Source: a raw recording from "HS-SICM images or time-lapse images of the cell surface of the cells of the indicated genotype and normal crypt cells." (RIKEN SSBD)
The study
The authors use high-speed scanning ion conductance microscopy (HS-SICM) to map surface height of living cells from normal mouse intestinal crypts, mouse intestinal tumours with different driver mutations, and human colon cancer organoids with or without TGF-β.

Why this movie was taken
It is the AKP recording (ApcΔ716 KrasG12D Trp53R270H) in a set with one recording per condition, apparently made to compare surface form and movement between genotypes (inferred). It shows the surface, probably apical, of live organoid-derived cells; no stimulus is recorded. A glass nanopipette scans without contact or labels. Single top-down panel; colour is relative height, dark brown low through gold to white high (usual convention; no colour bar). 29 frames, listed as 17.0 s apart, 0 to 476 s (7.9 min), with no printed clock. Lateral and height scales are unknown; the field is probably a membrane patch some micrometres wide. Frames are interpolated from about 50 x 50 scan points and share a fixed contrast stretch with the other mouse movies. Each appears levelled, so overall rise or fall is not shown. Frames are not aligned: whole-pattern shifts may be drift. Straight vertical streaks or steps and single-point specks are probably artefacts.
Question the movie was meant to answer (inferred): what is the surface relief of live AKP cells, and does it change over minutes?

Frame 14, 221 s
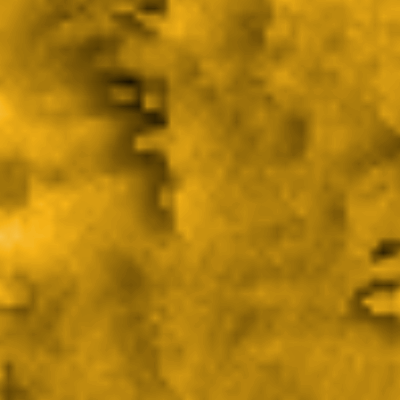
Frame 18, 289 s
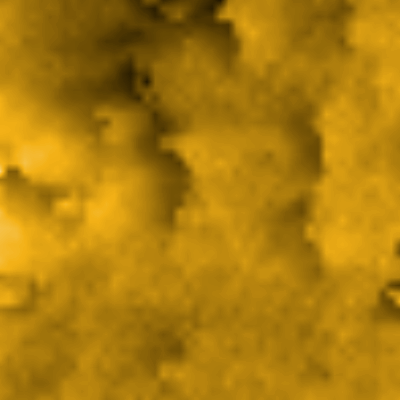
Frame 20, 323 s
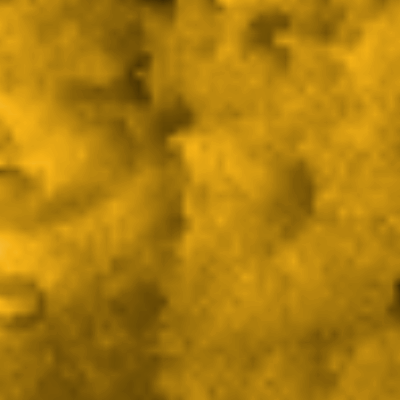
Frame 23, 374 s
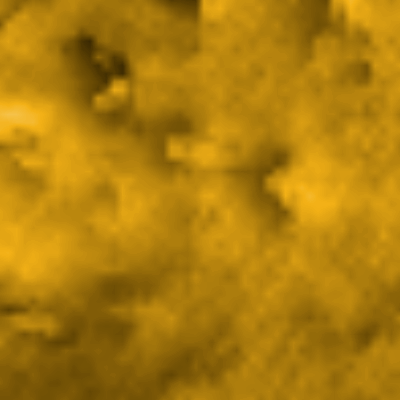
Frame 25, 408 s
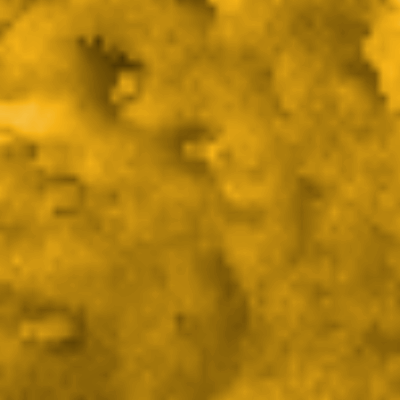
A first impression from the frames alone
A repeated sequence: a raised body gains an encircling groove, then sinks to leave a hollow. Frames: the notes treat these as three separate events, but they share an order. The second furrow knob stands in a narrow moat at 221 s, shrinks to 272 s, and leaves a dark hollow by 289 s. The small knob on the opposite lobe is bright at 391 s, outlined by dark grooves at 408 s and gone at 425 s, with a hollow close to its drift-corrected position at 459-476 s. The raised bar is ringed at 425 s, the ring widens at 442 s, and a basin lies there at 459 s. Established: cells retract protrusions, and can engulf surface-bound bodies or close macropinocytic cups, though a typical cup is a raised rim around a low centre, unlike this. Inference: one stereotyped retraction or internalisation process may act at several sizes. Dips around a steep body could also come from the pipette responding to its side walls, and the small hollow may be unrelated.

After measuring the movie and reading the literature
One sinking bar, not a repeated ring-and-sink sequence
On these mouse gut tumour cells one raised bar flattens and leaves a basin within about a minute, but none of the three supposed examples clearly shows groove-then-sinking as a set order, and similar grooves lie beside knobs that stay up for minutes, so a repeated sequence is not supported.

The first reader proposed that three raised bodies on an AKP tumour cell surface share one order: body, encircling groove, sinking, hollow. Only 1 of 3, the bar, ends in a lasting hollow at its own site. Dye uptake, a rotated rescan and raw heights, which a mechanism would need, are unavailable.

The bar is a solid single event. Its core fell from 327 to 172 colour units between 408 and 459 s while its surround stayed at 253-281, and a basin replaced it. It lowered nearly in place at 425-442 s; later matching is ambiguous near the field edge. Its groove did come before its fall, as the reader said, but by at least 100 s: it was present at 221-323 s with the bar at full height.

The furrow knob has a moat at 221 s but no height loss through 272 s. At 289 s it drops along with its neighbourhood, though further than it, and a similar peak is back one frame later. There is no lasting hollow.

The small knob is about two scan points across and its groove is open on one side. The later hollow is about four points from its drift-corrected site, and a dip was already beside it when it was brightest.

Grooves also persist without sinking: 17 of 17 frames at a right-edge tongue and 28 of 28 at a furrow-wall knob. The tracker favours grooved points and the wall knob borrows part of its groove from the furrow, so these are supportive rather than decisive. Of 90 detections followed for 51 s, 63 are still moated, against 6% of random points; the share lying well below surround is unchanged, 51% then 50%. They come from about 30 linked tracks, 17 of them under three frames. Height loss is also not special to moated bodies: 2 of 9 drift-tolerant loss patches are the bar.

Interpolation did not create the moats, which are in the native samples, and their polarity is specific in this movie (3.62 against 0.34 per frame inverted). Whether they are true clefts or the pipette's response to steep walls is undecided; SICM artefacts of pipette shape are known. Levelling may contribute to the furrow dip.

No other movie showed the sequence by eye in sampled frames, but three are too rough for the detector. The source paper was not found. The nearest opened paper, PMC6593877, follows labelled pits by live SICM. What remains is one unlabelled bar subsiding into a basin in one movie, probably ordinary retraction (inference).

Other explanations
1. One stereotyped retraction or internalisation at several sizes (first reader): for, the bar; against, 1 of 3 fits, and moated bodies persist. About 5%.
2. The bar alone is internalised (macropinocytosis-like): for, widening depression; against, no raised rim or closure seen, no dye. About 5%.
3. Narrow moats are SICM edge responses to steep walls: for, about one scan point wide and persistent; against, the furrow is real relief and wider. About even odds for the narrow moats; compatible with the best explanation and not testable without pipette size, scale or scan direction.
4. The bar leaves sideways at the left edge: for, its last high points are at that edge and one ambiguous match at 459-476 s lies 7 points left; against, the tissue drifts right and the bar lowers nearly in place at 425-442 s. About 10%.
5. Levelling or display change: against for the bar, since surround is steady while the core falls 155 units; plausible for part of the furrow dip at 289 s.

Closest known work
Nearest opened: PMC6593877 (passages): live SICM with fluorescence follows clathrin-coated pits forming and internalising, and mentions dynamic microvilli-like protrusions. Same: live SICM of small relief changes. Differs: pits identified by clathrin; no moated body sinking. What is left as new is only an unlabelled bar subsiding into a basin, n=1.
PMC13213987 (opened, passages): invaginations form at bleb bases during expansion and dissolve on retraction. Same: inward membrane at a protrusion base. Differs: light/electron microscopy, and the invagination goes as the bleb retracts.
PMC12454638 (opened, passages): SICM suffers artefacts from non-contact operation and pipette shape; the passages read do not show this moat.
PMC13087940 (opened, passages): review; SICM has resolved endocytic pits forming and disappearing.
PMC3522950 (opened, passages): SICM modes and steep samples; no moat artefact in passages read.
PMC7616836 (search abstract only): macropinocytic cups are raised cups or flaps, unlike this.
PMC3352948: not available.

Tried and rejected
Whole-frame integer-step registration (r 0.51-0.85), replaced by local half-point registration with bodies masked. Local registration around the bar fails from 408 to 425 s (r=0.28), so bar boxes were placed by hand. The moat detector is not specific in crypt, AKF and AKT and rarely picks up the bar (once, at 425 s), although it finds the obvious tongue and wall knob. The drift-tolerant drop search finds the bar but needs at least 4 points, so it could miss the small knobs. Could processing have made it? Colour rendering, the fixed stretch and interpolation: cubic overshoot was rejected as the source of moats (bilinear fits better, residual 1.9 vs 3.7; grooves are in native samples). Per-frame levelling can shift heights and may contribute to the 289 s furrow dip, but does not explain the bar. Hand choice of three bodies from one movie could produce an apparent shared order.

